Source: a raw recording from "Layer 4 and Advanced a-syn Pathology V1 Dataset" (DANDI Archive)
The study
Alpha-synuclein preformed fibrils, which seed Lewy-like aggregates as in Parkinson's disease and Lewy body dementia, were injected into mouse primary visual cortex (V1). Neuronal calcium was later imaged there in vivo, in layer 4 at 3-6 months and in Thy1-jRGECO1a mice at 11-13 months.

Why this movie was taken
It is one of many runs collected to follow activity at an advanced stage. It shows live Thy1-jRGECO1a mouse 1215, 13 months after injection; the file does not say whether it received fibrils or was a control. The run is labelled DG, read as drifting gratings; stimulus times are not stored. Two-photon imaging shows jRGECO1a, a red calcium indicator in excitatory neurons that brightens when they fire; it does not label aggregates. Left: fluorescence, fixed contrast. Right: dF/F of the same field against each pixel's 30th percentile in this clip, black 0%, white +36%; fine speckle is noise and embossed edges are tissue motion. The clip is a 0-59.6 s excerpt (raw frames 282-881 of 1500, 10 Hz), 4 raw frames averaged per frame (0.4 s), rigidly aligned and smoothed in time and space, so brief events are blurred. Bleaching is uncorrected. Spatial scale is not recorded; the view may be rotated or mirrored.

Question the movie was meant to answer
What activity, if any, do excitatory neurons in this V1 field show during a visual stimulation run, and where and when?

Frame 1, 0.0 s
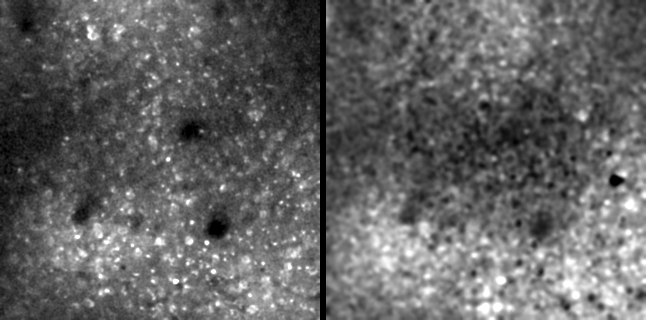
The field is a living patch of mouse visual cortex in which Thy1-driven jRGECO1a reports calcium in excitatory neurons. When these cells spike, calcium enters through voltage-gated channels and the indicator brightens; it then dims quickly as pumps and exchangers clear the calcium, with half-decay times of 110-180 ms reported in Thy1-jRGECO1a lines (PMC6181368). Drifting gratings normally drive subsets of V1 neurons tuned to orientation and direction, while locomotion and arousal shift activity across the population. The run probes how this circuit behaves 13 months after injection, though fibril or control status is unknown.

Faint rings are probably somata with indicator excluded from the nucleus, set in glowing neuropil of dendrites and axons. The compact bright puncta may be neurites, lysosomal indicator, which accumulates in these lines (PMC6181368), or lipofuscin, which builds up in ageing mouse cortex (PMC10067636). The round dark holes are probably vessels, which carry no indicator.

At the outset the tissue below the lower vessels sits about 25% above baseline and the central tissue about 12%. This could be shared population activity, but unbleached indicator or a slight focus shift would also raise the signal broadly. One sharp dark spot at the margin is no hole: fluorescence there equals that of the tissue around it, so it is dark only against a baseline drawn from the whole clip, and does not show silencing. A single frame cannot separate these.

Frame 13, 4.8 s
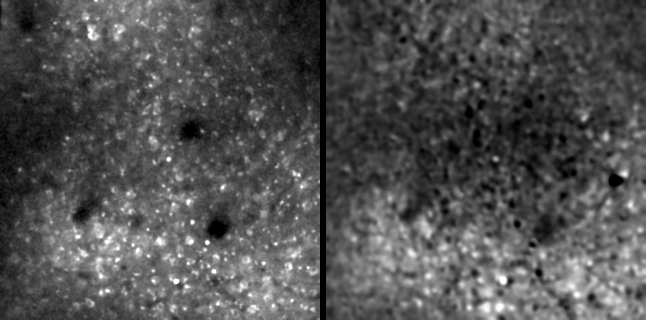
The excitatory network's shared signal holds or rises slightly over the first 1.6 s, then sinks over about three seconds. The fall is steepest in the upper neuropil, from about 20% to 11% above baseline, while tissue below the lower vessels drops from about 25% to 19% and stays the brightest. A brief plateau before the fall fits bleaching alone poorly. Summed calcium in dendrites and axons could fade this way as firing slackens after a shared input or arousal, but this is a guess.

Tissue movement competes with that reading: from about 3 s, sharp dark specks, some paired with bright edges, multiply through the central and upper tissue, probably as small structures shift within or out of the focal plane. The upper signal seems to stop at a straight edge, but dim tissue begins there and the map damps dim pixels; in the fluorescence itself the neuropil beyond the edge falls too, from about 20% to 14%, so the edge is no boundary of activity.

One short, neurite-like segment above the central tissue brightens by 1.6 s and fades by 4.8 s, possibly local calcium or displacement. No soma shows a convincing isolated transient, so grating-driven responses are not evident here.

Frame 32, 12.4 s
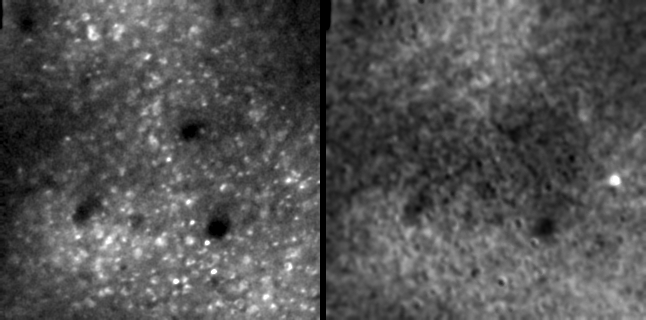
The shared neuropil signal now rises and falls repeatedly: after bottoming at 5.6 s the upper tissue brightens by about 9 points to a peak near 7.6 s, is still high at 8.8 s, sinks by 10.0-10.8 s and rises again from 11.2-11.6 s. Recovery rules out bleaching as its sole cause. The lower and central tissue join in with only a few points, so one upper population dominates. Recurrent population input, from gratings or arousal, could do this, but so could reversible tissue displacement: the speck pattern of 4.8 s largely returns at 10.0 s as the neuropil dims, and small structures smear diagonally at 12.4 s. The tissue below the lower vessels declines more steadily, so bleaching may contribute there.

The clearest local change is at the margin, where the spot that was only as bright as its surroundings until about 8 s brightens in place. It climbs over about three seconds to roughly twice the local fluorescence by 11.6 s, while bright puncta a cell's breadth away barely change. Whole-tissue displacement should have altered those neighbours too, so a small soma or neurite gaining calcium, or one small bright structure entering the focal plane, fits better. The other cells do not join it, so tuned ensemble activity remains unproven.

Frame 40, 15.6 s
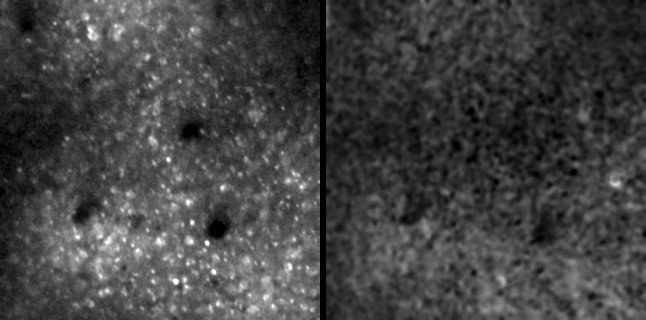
The upper neuropil completes another rise and fall, and this time it overlaps a tissue movement. Its signal was already climbing before the tissue smeared: the smear is strongest at 12.8 s, upper neuropil peaks near 13.2 s at about 20% above baseline, dims by 14.4 s and falls below 9% by 15.6 s, while lower tissue sinks from its 12.8 s level. A brief bout of movement or arousal could both displace the brain and recruit population firing. A second, weaker smear at about 15.6 s comes with no neuropil rise at all, so in-plane displacement alone does not brighten this tissue; a shift in depth remains possible.

A short, neurite-like segment and several cell-sized spots brighten with this neuropil and fade with it, a little more strongly than the tissue around them, so they may belong to the same active population but offer little evidence of independent firing.

The compact marginal structure loses more than half of its excess between 12.4 and 13.6 s, during and just after the smear, yet it stays over 40% brighter than the tissue around it and regains part of its brightness by 15.6 s. It has not gone: its ring is only the part exceeding a baseline that already includes it. A partial fade that leaves a lasting bright spot does not look like one burst of spikes.

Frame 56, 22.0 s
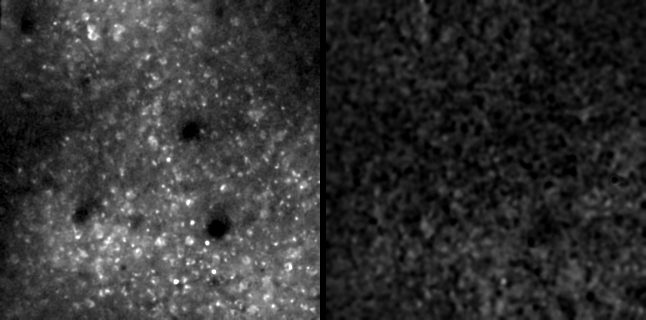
The excitatory network drifts toward a quieter shared state, with no new rise in upper neuropil to follow the earlier ones. The lower tissue, which had stayed most elevated, gradually loses signal from about 12% at 15.6 s to about 6% at 22.0 s. The fall takes seconds, far longer than jRGECO1a needs to dim after one burst, so if calcium explains it, firing in many neurites probably dwindled gradually as drive or arousal eased. Bleaching or slow focus drift could produce the same decline.

The compact marginal structure stays in place and keeps glowing, fluctuating between about 50 and 90% brighter than its surroundings: it is brightest near 18 s, fades by 20.0 s and is near its weakest at 22.0 s. Its ring or dark centre means only that it has dropped near its own whole-clip baseline. Dark specks and streaks spread through neighbouring tissue at 16.8-18.8 s, evidence of local movement that could modulate so small an object. A small spot below the lower vessels also fades, amid the same movement. No soma shows a convincing isolated transient, so grating-tuned responses remain undetected.

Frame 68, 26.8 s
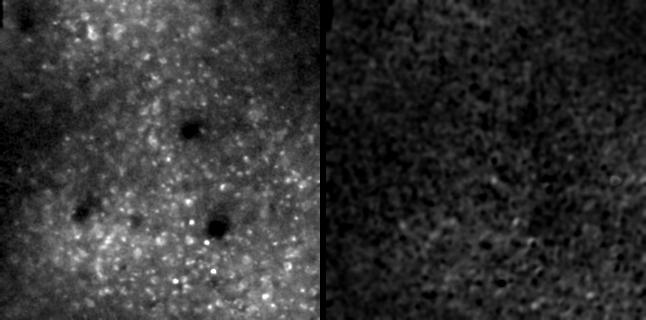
The excitatory network stays in its quiet shared state, with upper and central neuropil sinking to within a few percent of baseline by 26.0 s. The tissue below and beside the lower vessels keeps only a weak, slightly falling excess. With no rise larger than about a percent in four seconds, any shared drive behind the earlier swings was probably weak or absent, although a sparse response in a few tuned cells could still be lost in the noise.

At 26.4-26.8 s the tissue moves: puncta blur, and the alignment shift exposes a blank strip at the field's edge. Several compact spots near the lower vessels brighten together while others darken, so displacement explains them better than synchronous spiking. In the same interval every part of the field gains two to three points of diffuse signal, the upper tissue no less than the rest. In-plane displacement does not raise the mean fluorescence of a whole region, so this could be arousal accompanying the movement, or a small change of depth.

One small spot below the lower vessels stays bright through 26.0 s and is lost with the movement. Such steadiness does not resemble a brief burst of spikes. The marginal structure also persists, about half as bright again as its surroundings. No soma shows a convincing transient.

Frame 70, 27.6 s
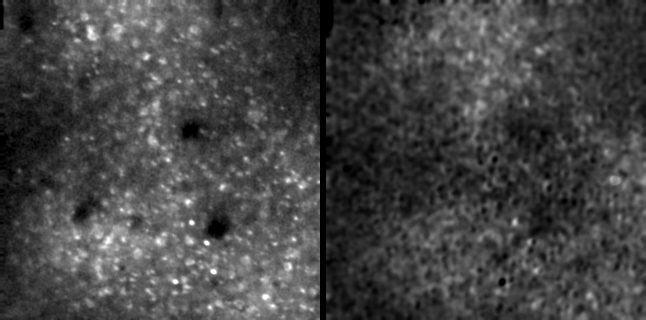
The excitatory network leaves its quiet state: neuropil brightens together across the field. The upper rise is steepest, from 5% above baseline at 26.8 s through 9% at 27.2 s to 14% at 27.6 s. The lower tissue, the area near the marginal structure and the tissue around the central vessel rise at the same time by about four to five points each, so the central tissue is weaker but not late.

The sideways shift and the brightening begin within the same 0.4 s step, too close to order here, but the signal keeps growing for the next 0.8 s while the tissue is already displaced. A movement or arousal bout that recruits many neurites would do this; in other V1 recordings, locomotion enlarges excitatory calcium transients during visual stimulation (PMC5030095). A focus shift remains possible, because axial displacement during running also changes the brightness of small structures (PMC7318612), and dark specks with bright rims persist in central tissue.

Small spots and a short neurite-like segment rise with the surrounding neuropil, and no soma stands out, so grating-tuned firing remains unproven.

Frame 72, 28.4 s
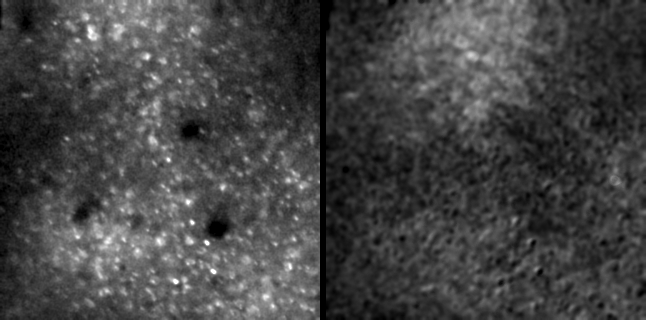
The neuropil rise reaches its peak everywhere at about 28.0 s. Upper tissue gains about 16 points over its quiet level, roughly twice the gain of lower, central and marginal tissue (7-9 points), and by 28.4 s every region has begun to fall, the upper one least. The recruitment is therefore field-wide but uneven, centred on a pool of dendrites and axons in the upper tissue. The same upper patch led the swings near 7.6 and 13.2 s, which favours a locally stronger shared input or a repeatable optical sensitivity of that place over chance.

Displacement is not weakened as a rival: the tissue smears diagonally, most strongly at 28.0 s, and the central specks probably fade because they are smeared. The glow's abrupt flank should not be read as a boundary, since dim tissue begins there and the map damps dim pixels; in the fluorescence itself the rise tapers gradually on both sides.

Several compact, cell-sized spots in the upper tissue brighten above the glow at 28.0-28.4 s. They could be active somata or neurites, but they rise with the neuropil, so independent or grating-tuned firing remains unproven.

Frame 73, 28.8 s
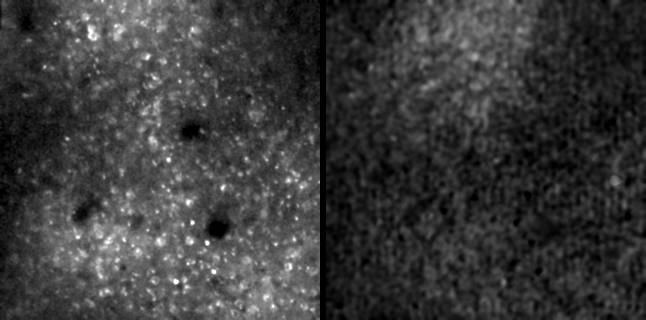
The network-wide signal now falls, in the upper pool of dendrites and axons and elsewhere alike. Upper neuropil drops from about 17 to 13% above baseline in 0.4 s, while lower and marginal tissue loses about a third of its remaining signal, so the glow retreats toward the top of the field and central tissue sinks toward its quiet level. A fall of this speed is compatible with firing that slackens: jRGECO1a itself, with a half-decay of 110-180 ms in these mice (PMC6181368), could follow a sudden stop at least as fast.

Tissue position changes in the same interval, however. The diagonal smear subsides, puncta sharpen, and the dark-and-bright specks near the lower vessels largely disappear. Because signal and position return together, as they rose together, a change of focus remains a rival for part of the fall.

The marginal structure keeps the brightness it had at 27.6 s. The compact upper spots shrink and dim with their surroundings, whereas the short neurite-like segment persists weakly. None shows firing independent of the neuropil.

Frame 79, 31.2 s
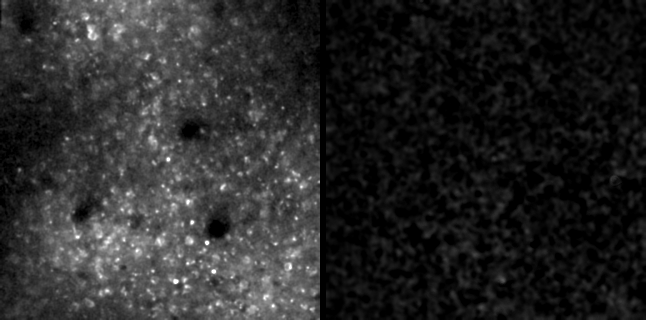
The upper pool of dendrites and axons returns to rest, and the network settles into its most uniform quiet state so far. Upper neuropil weakens from 13% at 28.8 s to 5.5% at 30.0 s and 2% at 31.2 s; the tissue below the lower vessels gets there first, losing most of its excess by 29.6 s. From its 28.0 s peak the upper signal takes about 1.1 s to halve, several times longer than the indicator's own half-decay of 110-180 ms (PMC6181368). If it is calcium, it therefore mostly reflects firing that wanes over a second or two, longest in the upper pool, though the smoothing in time also stretches it. Rise and decay together span roughly 4 s.

Tissue settling remains a rival explanation, because a wavy texture fades over the same interval.

The short neurite-like segment fades with its surroundings by about 30.0 s. The small steady spot below the lower vessels, lost when the tissue shifted, is back from about 28.8 s as the tissue returns, so its reappearance is displacement reversing rather than local calcium. The marginal structure dims modestly but stays well above its surroundings.

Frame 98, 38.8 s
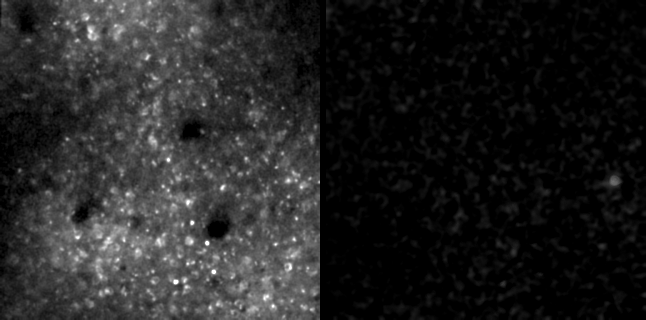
The excitatory network stays at rest, with no part of its neuropil more than about 3% above baseline. Two faint upper swells, near 34.4 and 37.6 s and about two points each, fade within about a second, too slight to establish renewed shared input.

One small structure at the field margin stands out, but it is not newly active. It has glowed in the same place since about 9 s; here it brightens modestly by 33.6 s, from about 70 to 80-90% above its surroundings, and holds that level through 38.8 s, which the map shows as a ring filling into a spot. Thy1-jRGECO1a signals halve within 110-180 ms once firing stops (PMC6181368), so a calcium explanation would need nearly continuous spiking for half a minute, far longer than a response to a single grating. A small bright object that came into the focal plane, such as indicator held in a lysosome or a swollen neurite, is simpler, with slight changes of depth setting its brightness. Neither its identity nor its spiking can be decided from this field.

No soma shows a convincing isolated transient.

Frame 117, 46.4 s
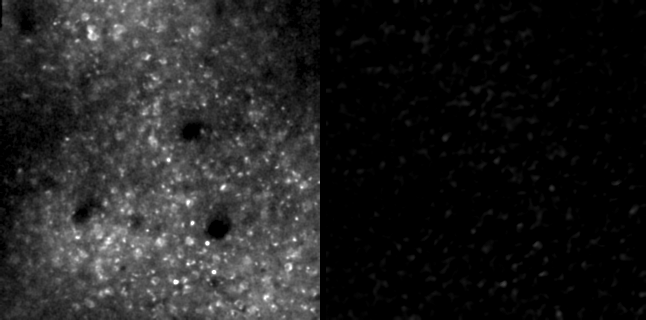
The excitatory network remains quiet and sinks slightly further. A faint rise of about a point at 40.0 s is gone by 41.2 s, too slight and uniform to show recruitment of a tuned group. By 45.2 s upper neuropil is nearly 3% and most other tissue 1.4-3% below baseline, a drop the map hides because it clips negative values; bleaching or a further fall in resting activity could produce it. Upper neuropil then regains about 2.5 points by 46.4 s, a small swell also hidden there.

The compact structure at the field margin does not switch off. Its fluorescence stays about 70-90% above its surroundings throughout, dipping only modestly toward 46.4 s. It seems to shrink to a crescent and vanish because, after so long in place, it forms part of its own baseline while the whole field slowly dims beneath it. Its fading outline is therefore neither firing that tapers off nor clear evidence of drift out of focus, and its persistence for over half a minute argues against a burst of spikes.

No soma shows a convincing grating-driven transient.

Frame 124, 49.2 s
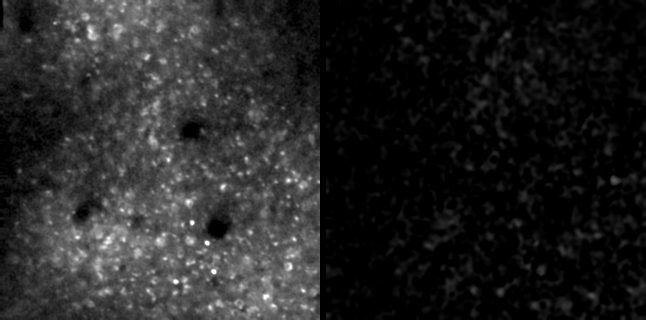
The excitatory network rests until about 48.0 s, then begins a weak, broad rise. The first increase is in neuropil near the field margin, beside the upper pool and below the lower vessels, at 48.4-48.8 s. By 49.2 s it reaches the upper tissue and the area between the two lower vessels, with gains of only one to four points, well below the 27-28 s swing. A rise after a long decline cannot be bleaching. Many dendrites and axons may be gaining a little calcium as shared drive or arousal returns, but puncta soften slightly at 48.8-49.2 s, so a small focus shift could do the same.

The marginal structure, still clearly brighter than its surroundings, gains a little by 48.0 s and more by 49.2 s, along with the neuropil. The changes are no larger than its earlier fluctuations, so they do not show that it leads the network. No soma shows a convincing grating-driven transient.

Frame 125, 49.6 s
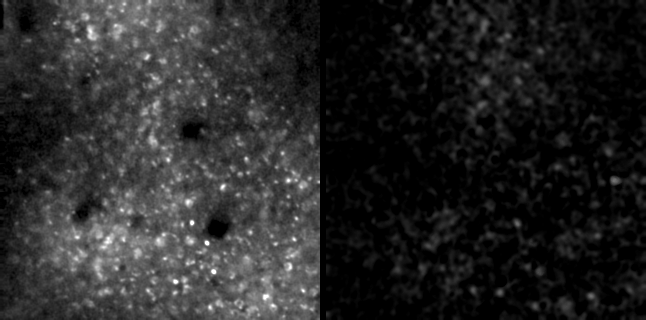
The weak network rise becomes concentrated in the upper pool of dendrites and axons, the same tissue that led the 27-28 s swing. Neuropil above and beside the central vessel brightens over 0.4 s, while tissue below the lower vessels changes little and the area left of the central vessel stays at baseline. A returning shared drive, probably arousal or visual input, could load these neurites with calcium first; their repeated involvement may instead reflect an optical sensitivity of this region.

Several compact, roughly soma-sized spots in the upper tissue now stand slightly above the diffuse glow, where 49.2 s showed only faint patches. They could be excitatory somata or neurites joining in, but they rise with the neuropil and remain weak. Small rounded dark gaps beside some of them also become clearer, so a slight focus shift may contribute, although the raw puncta keep their positions. The marginal spot holds steady, and no cell fires clearly on its own.

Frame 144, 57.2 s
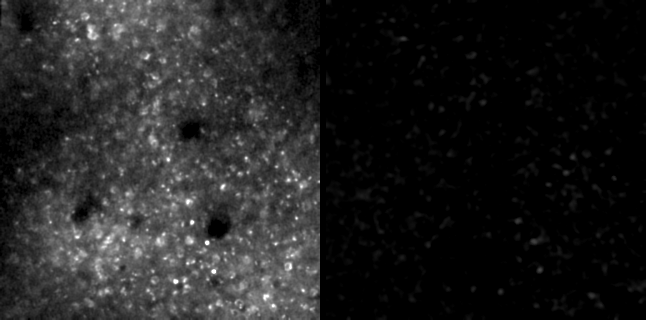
The upper pool of dendrites and axons holds its weak glow to 50.8 s, after neuropil below the lower vessels has already dimmed, then returns to baseline by 52.0 s. Shared input probably waned and calcium was cleared. Several compact, cell-sized spots above the central vessel brighten more than the tissue around them and fade with it. That is compatible with active cells or neurites sharing the input, but not with independent firing. The marginal structure keeps glowing, though it no longer exceeds its baseline clearly.

The whole rise spans about 3.5 s, like the 27-30 s swing but weaker. The field then sinks to its lowest at 53.6 s, about 4% below baseline in the upper tissue, which the map hides. From there neuropil climbs again to a peak at 56.4 s, by about six points in the upper tissue and two to four elsewhere, and falls back by 57.2-57.6 s. This is a swing nearly as large as the one at 50 s, in much the same upper patch, but most of it lies below the map's floor. Puncta blur at 54.4 s, before the peak, so movement or arousal may again accompany it.

Unequal gaps between swings argue against a response to every evenly spaced grating, though a pool answering only some directions could do this too, and stimulus times are unknown. No soma shows a convincing isolated transient.

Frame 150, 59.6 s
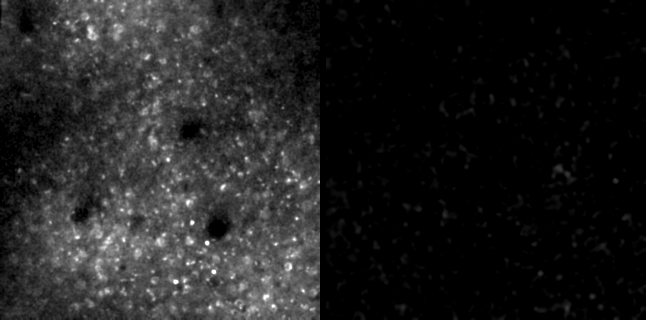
The excitatory network stays at rest to the end of the clip. After the fall from 56.4 s, upper neuropil is steady at nearly 3% below baseline from 58.0 s, with no further swing. The slight speckle returning at 59.6 s is no larger than earlier flicker.

One small, arc-shaped patch between the central vessel and the lower vessel stands out from 58.4 s and is strongest at 59.6 s. It could resemble a soma gaining calcium around a dark nucleus, but it reaches only about 5% above its local level, a value the same spot touched several times earlier in the clip. Many other places in the field change as much, upward or downward, in the same seconds. It is therefore not distinguishable from noise and small focus changes, and is not evidence of a cell firing.

Overall, the clip supports repeated neuropil swings, mostly weak, centred on the same upper tissue and partly entangled with movement, without convincing grating-driven firing of individual somata. It cannot tell whether pathology, arousal or imaging sensitivity explains that quiet.

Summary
Excitatory neurons in mouse V1 carry jRGECO1a, which brightens when spikes let calcium in and dims as calcium is cleared. Dendrites and axons form a glowing neuropil around probable ring-shaped somata, so shared input can appear as diffuse brightening.

Mean fluorescence falls by about 20%, mostly in the first 25 s and most below the lower vessels; bleaching probably contributes. On this slope ride brief swings, always strongest in the same upper tissue: peaks near 7.6, 13.2, 28.0, 50.0 and 56.4 s. The largest, from 26.4 to about 30.5 s, raises upper neuropil by 16 points and the rest of the field by 7-10, all peaking together. The 56.4 s swing, about six points, lies largely below the map's floor. Cell-sized spots in the upper tissue rise with the neuropil, while puncta below the lower vessels hardly follow. At the margin one compact structure brightens in place from about 8 s, reaches roughly twice the local fluorescence at 11.6 s, and stays clearly bright to the end; its later apparent comings and goings are effects of the baseline.

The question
The movie answers this partly. It shows neuropil swings, field-wide but strongest in the upper tissue, at 7.2-8.8, 11.6-14.4, 26.8-30, 48.8-51.5 and 55.6-57 s. The clearest is at 27.6-28.4 s, still visible at 28.8 s; the 22.0 and 46.4 s frames show the quiet state. Recovery after dimming excludes bleaching as the sole cause, but focus remains a rival. No soma shows a convincing isolated transient; the 59.6 s patch is within noise. A search for local transients found nine strong brightenings here, several of them during the 28 s smear, against more than a hundred in a grating run from another mouse, so clear somatic responses would have been detectable. A second 13-month run of this mouse was also sparse. Grating responses cannot be judged without stimulus times, and smoothing could hide brief firing. Nor can the quiet be attributed to alpha-synuclein, because treatment is unknown for all these mice.

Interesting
First, the same upper patch leads all five swings. This could mean a locally stronger shared input, such as long-range axons; neuropil responses to gratings are known to be broadly coherent in V1 (PMC5519560). Confidence is moderate that the patch is real, since its abrupt flank comes partly from the map's damping of dim pixels and the fluorescence tapers gradually; confidence that it is calcium is low to moderate. Imaging several depths with a calcium-insensitive second fluorophore would separate calcium from optical effects.

Second, the two largest swings, near 13 and 28 s, coincide with diagonal smearing of the tissue, yet a smear at 15.6 s brings no rise and the 7.6 s swing has no clear smear. Locomotion or arousal may recruit the network, as running enlarges excitatory responses in V1 (PMC5030095), but axial motion also changes the brightness of small structures (PMC7318612). Confidence is low. Running and pupil records, with axial tracking, would test it.

Third, many compact puncta below the lower vessels barely change as the neuropil swings, and the marginal structure stays bright for 50 s. They could be lysosomal indicator, known in these lines (PMC6181368), or lipofuscin, perhaps reflecting age or altered protein clearance. Their persistence is fairly certain, their identity is not. Emission spectra, indicator-negative littermates, and LAMP1 and phospho-synuclein staining of the same field in fibril and control mice would help.

